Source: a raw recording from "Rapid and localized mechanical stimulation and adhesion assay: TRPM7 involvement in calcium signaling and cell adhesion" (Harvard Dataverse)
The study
The authors vibrate the soft gel beside single human umbilical vein endothelial cells (HUVECs) with a glass probe and record intracellular calcium. One series varies the gel coating; the other compares siRNA against the ion channel TRPM7 with non-targeting siRNA.

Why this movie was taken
It is one of many single-field recordings, from the TRPM7 siRNA group (siRNA given 2 days earlier, according to the file name). Cells sit on fibronectin-coated polyacrylamide gel (about 20 kPa) at 37 C. Left: DIC. Right: same field, YPet/ECFP ratio of the Cameleon calcium sensor (higher = more calcium), log colour scale: blue 1.5 or less, cyan 2.0, green 2.7, yellow 3.7, red 5 or more. Brightness follows sensor fluorescence; colour in dim areas is unreliable. 40x widefield; pixel size not recorded (about 0.4 µm, inferred). 21 unevenly spaced frames over 486 s: every 30 s to 120 s, a pause, then about every 5-10 s from 198 to 246 s, then every 30 s. The stimulus (about 207 Hz, brief) fell in the unfilmed gap between frames 5 and 6; probe position is not logged. Ratio images are smoothed and background-subtracted, without bleach or drift correction.

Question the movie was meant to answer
Does the cell's calcium ratio differ before and after the probe vibration and, if so, where and for how long?

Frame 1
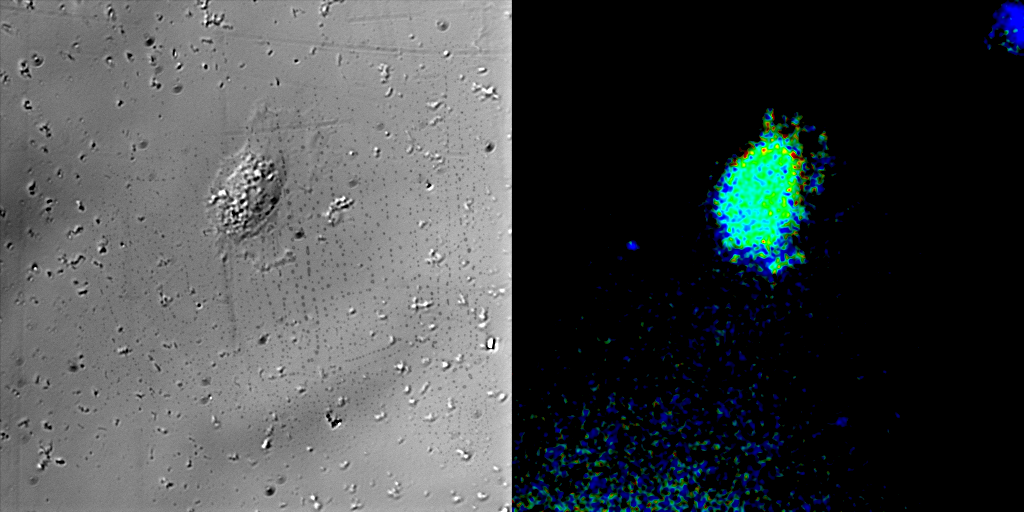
A single endothelial cell, with no neighbour touching it, grips a fibronectin-coated soft gel through integrin adhesions that link the matrix to actin under tension. Endothelial cells normally keep cytosolic calcium near 100 nM by pumping it out of the cell and into the ER; stretch can raise it by opening membrane channels or by triggering IP3-driven release from the ER. TRPM7, a calcium- and magnesium-permeable channel fused to a kinase, is one candidate for the entry route. This cell received siRNA against it two days ago, though how much channel remains is not shown. Vibrating the gel will pull on the adhesions and ask whether calcium still rises.

For now the cell appears to be at rest. Cameleon, whose YPet/ECFP ratio climbs as calmodulin binds calcium, reads about 2.2 through the thick cell body, with no wave or focal source. The fine mottling and the extreme values at the thin margins are probably noise from sparse sensor. In DIC the cell has a compact, granular, vesicle-rich centre, but a very thin lamella with ruffled edges reaches beyond it on three sides and holds little sensor; only one flank of the body lacks it. The cell is therefore spread and already lopsided, with adhesions probably out under the lamella as well as beneath the body. One frame cannot establish that this baseline is steady.

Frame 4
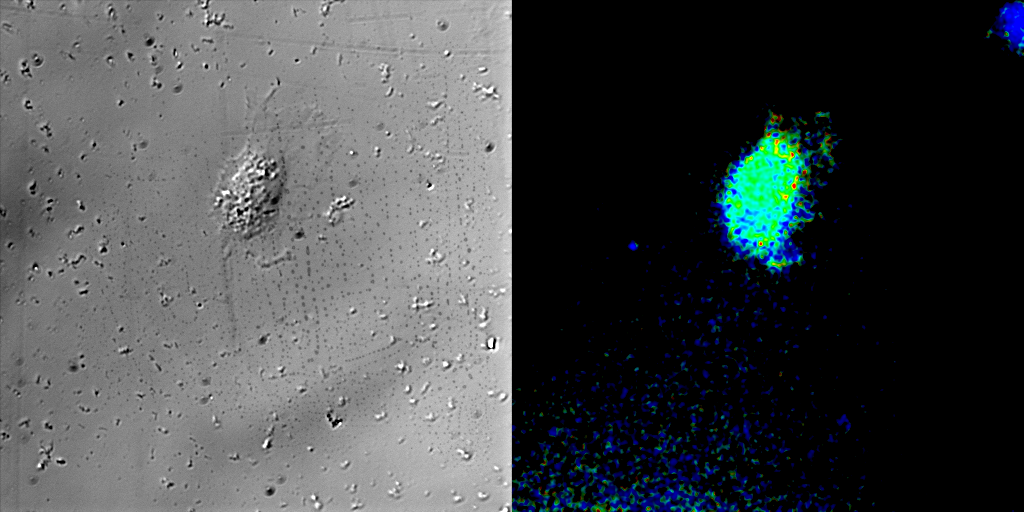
The cell holds its calcium steady while its edges remodel. Across these four frames, 0 to 90 s, Cameleon in the thick body stays at about 2.2, with no spreading wave or lasting focus. The scattered high specks near the fan-side margin change position from frame to frame, so they fit noise in thin, dim cytoplasm better than local calcium release. This suggests that leak and pumping are in balance, although a transient shorter than the 30 s sampling gap could be missed.

"At rest" therefore describes the calcium, not the cytoskeleton. Relative to fixed debris, the lamella throws out a thin spike whose tip advances about 7 µm in the first 60 s, while its broad, fan-like edge beside the spike ruffles. At the opposite end the thin rim draws in by 1-2 µm, and the body's bare flank moves inward by about 2 µm. Actin polymerization probably drives the protrusion and myosin contraction the retraction, as in other crawling endothelial cells. This happens before the vibration, so later edge movement alone cannot be credited to the stimulus.

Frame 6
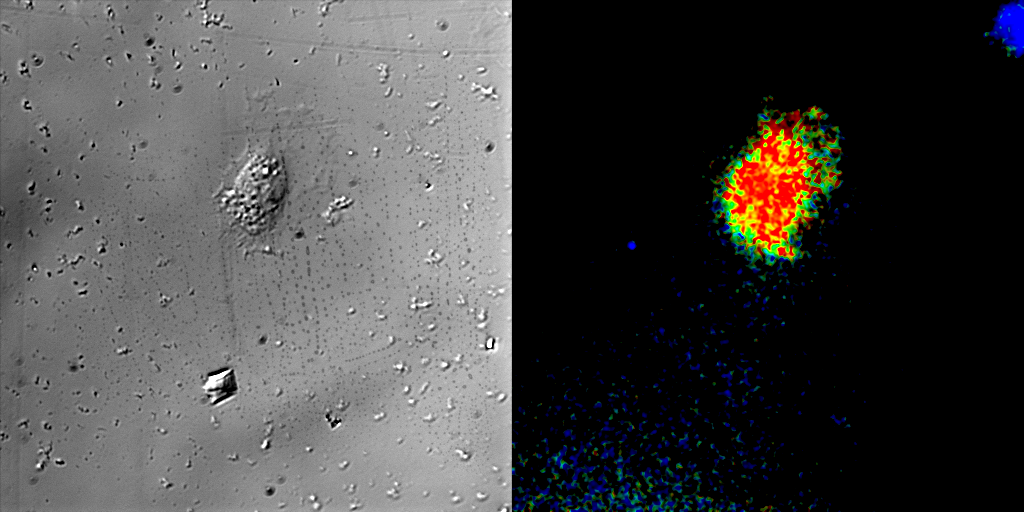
The cell now has high calcium throughout its body. Cameleon reads about 2.2 in the last pre-stimulus frame at 120 s, but about 4.6 in the body at 198 s, the first frame after the vibration, with nearly a third of the thick body at the display's ceiling. The corner object and a small speck beside the cell stay low; this argues only weakly against a field-wide shift, because both sit at or near the scale's floor. The vibration probably opened membrane channels: in earlier work with this method, whole-cell responses in HUVECs needed external calcium and then PLC- and ER-dependent release [PMC3203865]. A spontaneous transient remains possible. The unfilmed gap of about 78 s hides the onset, so the whole-body rise cannot reveal where calcium started, and the patchy rim is unreliable. A response here does not rule out TRPM7, since residual channel is unknown.

The earlier remodelling has gone further. The fan holds much more sensor, so thicker cytoplasm has probably moved into it, and the thin rim at the opposite end has drawn in by about 5 µm, against some 2-3 µm over the whole 120 s before. Calcium-driven myosin activity could speed such retraction, but the gap hides whether it quickened before or after the vibration. An angular object now lies on the gel beyond the retracting end. The probe is reported to have been lifted before imaging resumed, so it is probably debris or a mark left behind.

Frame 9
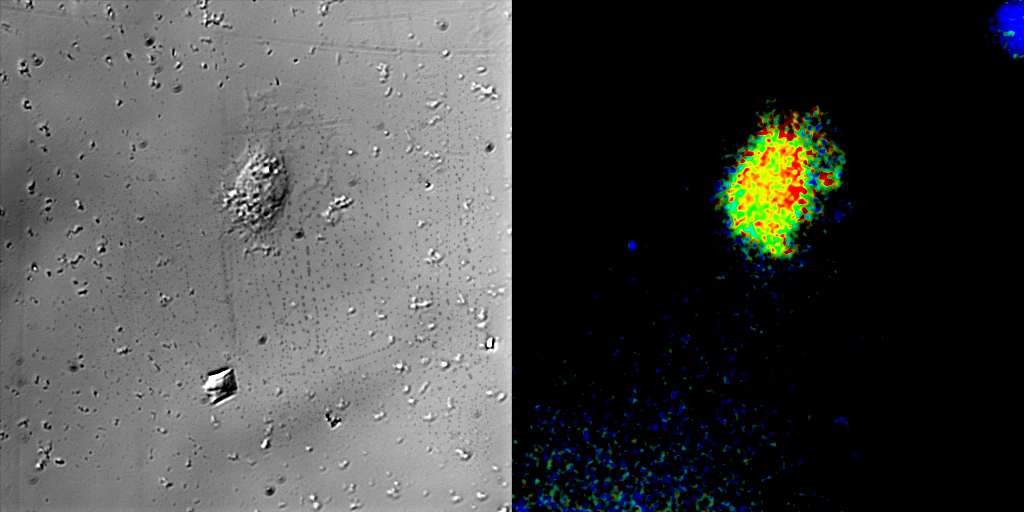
The cell is now clearing its calcium, though it has not returned to rest. The body's Cameleon ratio barely changes in the first 7 s (about 4.6), then falls over the next two frames to about 3.7, with much of the granular body at 3.0-4.0 against a baseline near 2.2. These four frames span 198 to 221 s, so clearance is quick. Pumps returning calcium to the ER (SERCA) and exporting it (PMCA) are probably outpacing a waning influx or release. The display's ceiling clips under a third of the body here, so the brief plateau is probably real, although the highest values are hidden.

The decline is slightly uneven: by 221 s the fan-side half of the body still reads about 4.1 while the opposite half is at about 3.6. Part of this is standing, because the fan side read some 5-7% higher before the stimulus too; only the remainder is a lag. That flank may have weaker pumping or lingering entry, but thin, dim cytoplasm makes the difference uncertain. No new wave or second rise appears. The rim that withdrew during the gap now holds its place, so the fall is not accompanied by obvious contraction or spreading. With TRPM7's remaining level unknown, the decay cannot identify the entry route.

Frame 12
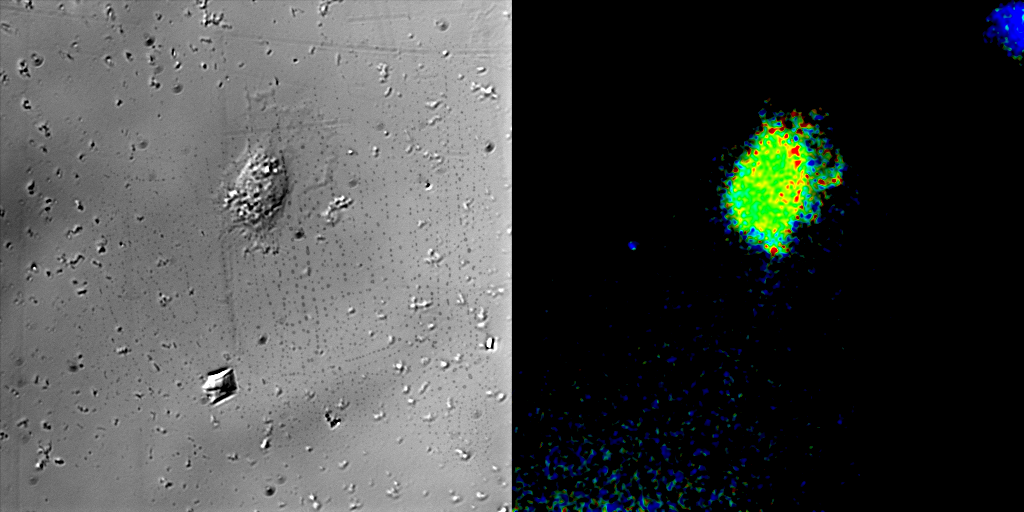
The cell is still clearing calcium, in smaller steps as it nears rest. The body's Cameleon ratio falls from about 3.7 at 221 s to about 3.0 at 239 s, with the largest drop in the first step and smaller ones after. About a third of the rise above baseline still remains, so recovery takes tens of seconds after filming resumes. The falling rate is close to a single exponential with a time constant of some 30-40 s, as expected when SERCA and PMCA bind less calcium at lower concentrations. A small residual influx, such as store-operated entry, could also be present, and the ratio cannot separate these.

The flank beside the fan falls too, its high zone breaking into scattered patches. That makes a strong sustained entry site there less likely; slower clearance or noise in thin cytoplasm fits better. The high speck at the trailing tip is probably also noise. No second rise appears and the cell's shape holds over these 18 s, so this part of the calcium decline shows no visible mechanical counterpart.

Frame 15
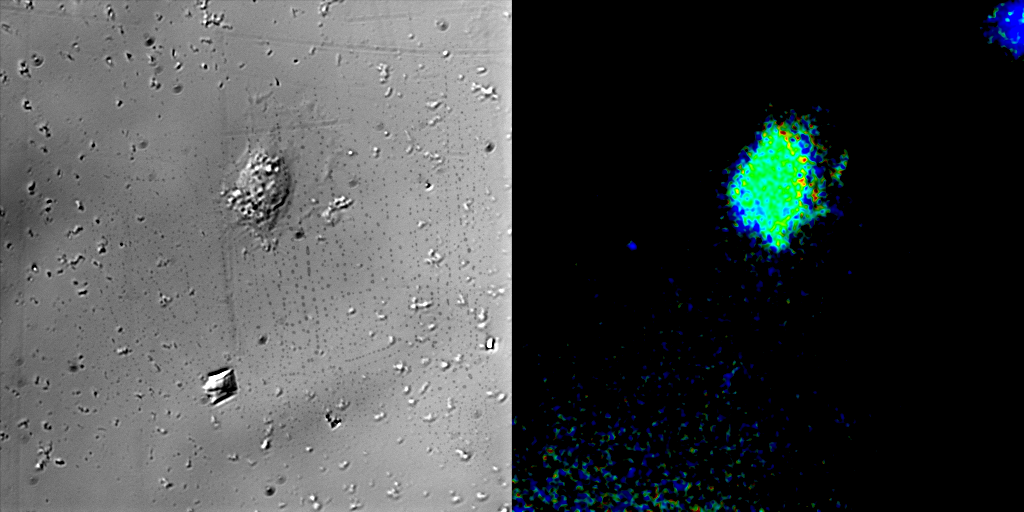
The cell has brought its calcium back almost to its resting level. The body's Cameleon ratio slips from about 3.0 at 239 s to 2.8 at 246 s, 2.45 at 276 s and 2.3 at 306 s, against 2.2 before the stimulus. The fall is fastest in the short first interval and slows over the two 30 s ones, so this is the tail of one continuous recovery. SERCA and PMCA have probably overtaken whatever entry or release remained, which makes a large lasting store-operated influx less likely. The ratio barely drifted in the 120 s before the stimulus, so bleaching probably contributes little.

Calcium therefore stayed clearly raised for at least about 80 s after filming resumed, plus an unknown part of the gap, and only a few percent of the rise is left by 306 s. The fan-side flank keeps only changing high specks, and the opposite rim reads low; both lie in dim cytoplasm, so neither shows a real gradient. The cell is moving again as calcium settles: its thin trailing rim, held in place through the faster-sampled frames, breaks into beads and pulls up toward the body, leaving fine strands that look like retraction fibres still tied to the gel.

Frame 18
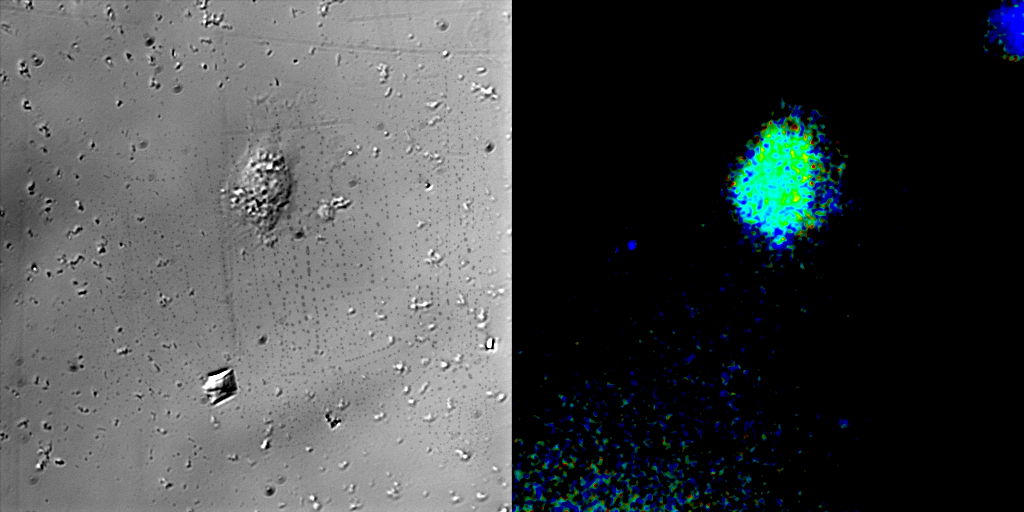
The cell finishes its recovery and holds calcium at rest. The body's Cameleon ratio goes from about 2.3 at 336 s to 2.2 at 396 s, which matches the pre-stimulus value and does not undershoot it. The slight decline is therefore probably the last of the clearance, with SERCA and PMCA again balancing leak. No second rise follows: only a single, self-ending transient is seen, although spikes shorter than 30 s could be missed.

The high specks along the fan-side flank thin out and shift, further weakening the case for a lasting entry site there. The small remaining difference between the two sides resembles the one present before the stimulus.

The cell itself keeps reshaping. Its trailing rim gathers into a narrow, granular tail with thin strands running back to the gel, and the body edges further toward the fan. On the fan side the lamella reaches a clump of debris, whose near part turns from an irregular scrap into a rounded, ruffled mass as faint sensor signal comes up over it. The cell is probably folding its edge over the clump; with no membrane label, climbing over it and engulfing it cannot be told apart.

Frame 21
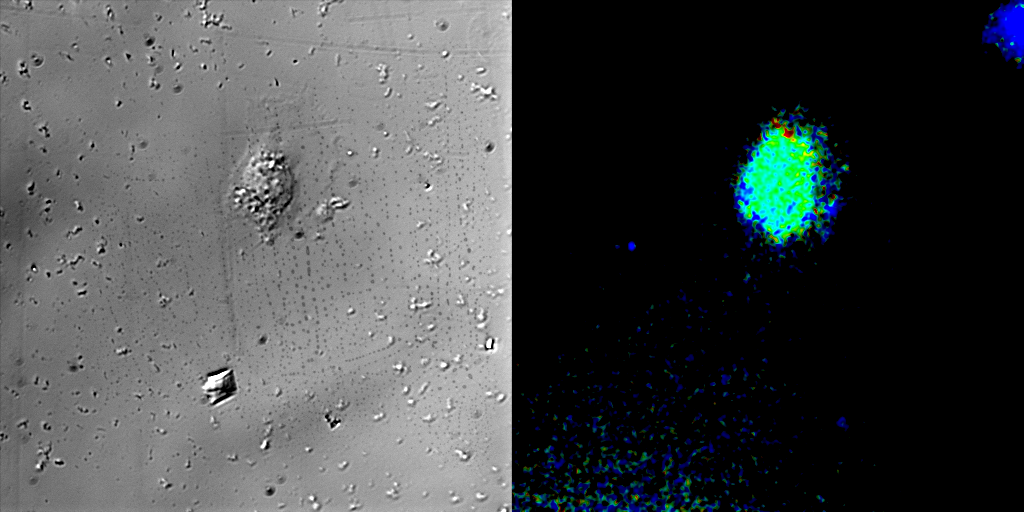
The cell ends the recording holding its calcium at rest. Cameleon stays at about 2.2 across the granular body through these last 90 s, the same as before the vibration, with no wave or second rise. A return to the starting value, with no further drift, also argues against strong bleaching. Calcium has now been near baseline for about 3 min, which implies that SERCA and PMCA are again matching leak.

A small high patch appears at the fan-end margin in the last frame only. Local release is possible, but specks have flickered in this thin, dim rim since before the stimulus, so noise is likelier. The cell is still on the move: its bare flank and tail draw in further, and more sensor-bearing cytoplasm spreads over the debris clump. Since the start, vesicles in the body have shifted about 6 µm toward the fan while the trailing edges have come in by roughly 8-12 µm, so the cell shortens from behind as it advances, probably by slow migration.

Overall, calcium differed clearly after the vibration: it was raised cell-wide, then nearly recovered by about 110 s after filming resumed. With one cell, an unfilmed onset and unmeasured knockdown, neither the trigger nor TRPM7's role can be settled here.

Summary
This endothelial cell grips a fibronectin-coated gel through adhesions tied to its actin skeleton, while pumps keep its cytosolic calcium low. Times follow the logged schedule. From 0 to 120 s, Cameleon reads a steady 2.2 in the body while the thin lamella ruffles and throws out a spike at one end and the opposite rim draws in. At 198 s, after the unfilmed vibration, the body reads about 4.6, with nearly a third of it at the display's ceiling. Stretch-gated entry, ER release or both probably caused this; in earlier work with this method, whole-cell responses needed external calcium and then PLC- and ER-dependent release [PMC3203865]. The ratio falls to about 3.7 by 221 s, 3.0 by 239 s and 2.3 by 306 s, close to one exponential with a time constant of 30-40 s, and is back at 2.2 by 396 s, where it stays to 486 s. SERCA and PMCA probably clear the calcium. Throughout, the cell creeps: vesicles in the body move about 6 µm toward the fan, cytoplasm fills the fan, the trailing rim collapses into a tail, and the leading side spreads onto a debris clump.

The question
The movie answers partly. Calcium clearly differs before and after: about 2.2 up to 120 s, about 4.6 at 198 s. It is cell-wide when first seen; its origin, onset and true peak are hidden by the gap and partly by the scale's ceiling. The corner object and nearby speck stay low, but they sit near the scale's floor and are weak controls. Better evidence is that four other recordings of the dataset (three TRPM7 siRNA, one non-targeting) show no more than a few percent change across the vibration gap, so the procedure alone does not double the ratio. Half of the rise is lost by about 30 s after filming resumes and all but a few percent by about 110 s, plus unknown time in the gap. The fan-side flank lags slightly, but part of that difference exists before the stimulus. Another non-targeting cell rose after vibration and again some 270 s later with no stimulus logged, so a spontaneous event cannot be excluded here. Without a sham recording or measured knockdown, neither causation nor TRPM7's role is established.

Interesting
First, the cell moves toward its fan, starting before the stimulus and continuing after calcium recovers. During the unfilmed gap the trailing rim withdraws about 5 µm, against 2-3 µm in the 120 s before, then holds still while calcium falls. Calcium-driven myosin contraction could link the two. I am confident of the displacement, less so of the link. Unbroken imaging with labelled actin and myosin, with and without vibration, would test it.

Second, calcium falls slightly later along the fan-side flank. Weaker pumping or lingering entry there is possible, but my confidence is low because that side also reads a little higher at rest. A cytosolic and a membrane-targeted sensor, with alignment-corrected ratios and PMCA or entry blockers, could separate these.

Third, a cell given TRPM7 siRNA still shows one large transient, while the three other cells of this group that I compared do not respond. Knockdown may have been weak in this cell, another channel may suffice, or the rise may have been spontaneous; I am sure of the transient but not of these readings. Staining each imaged cell for TRPM7 afterwards, with sham vibration and external calcium removal or ER depletion, would separate them.

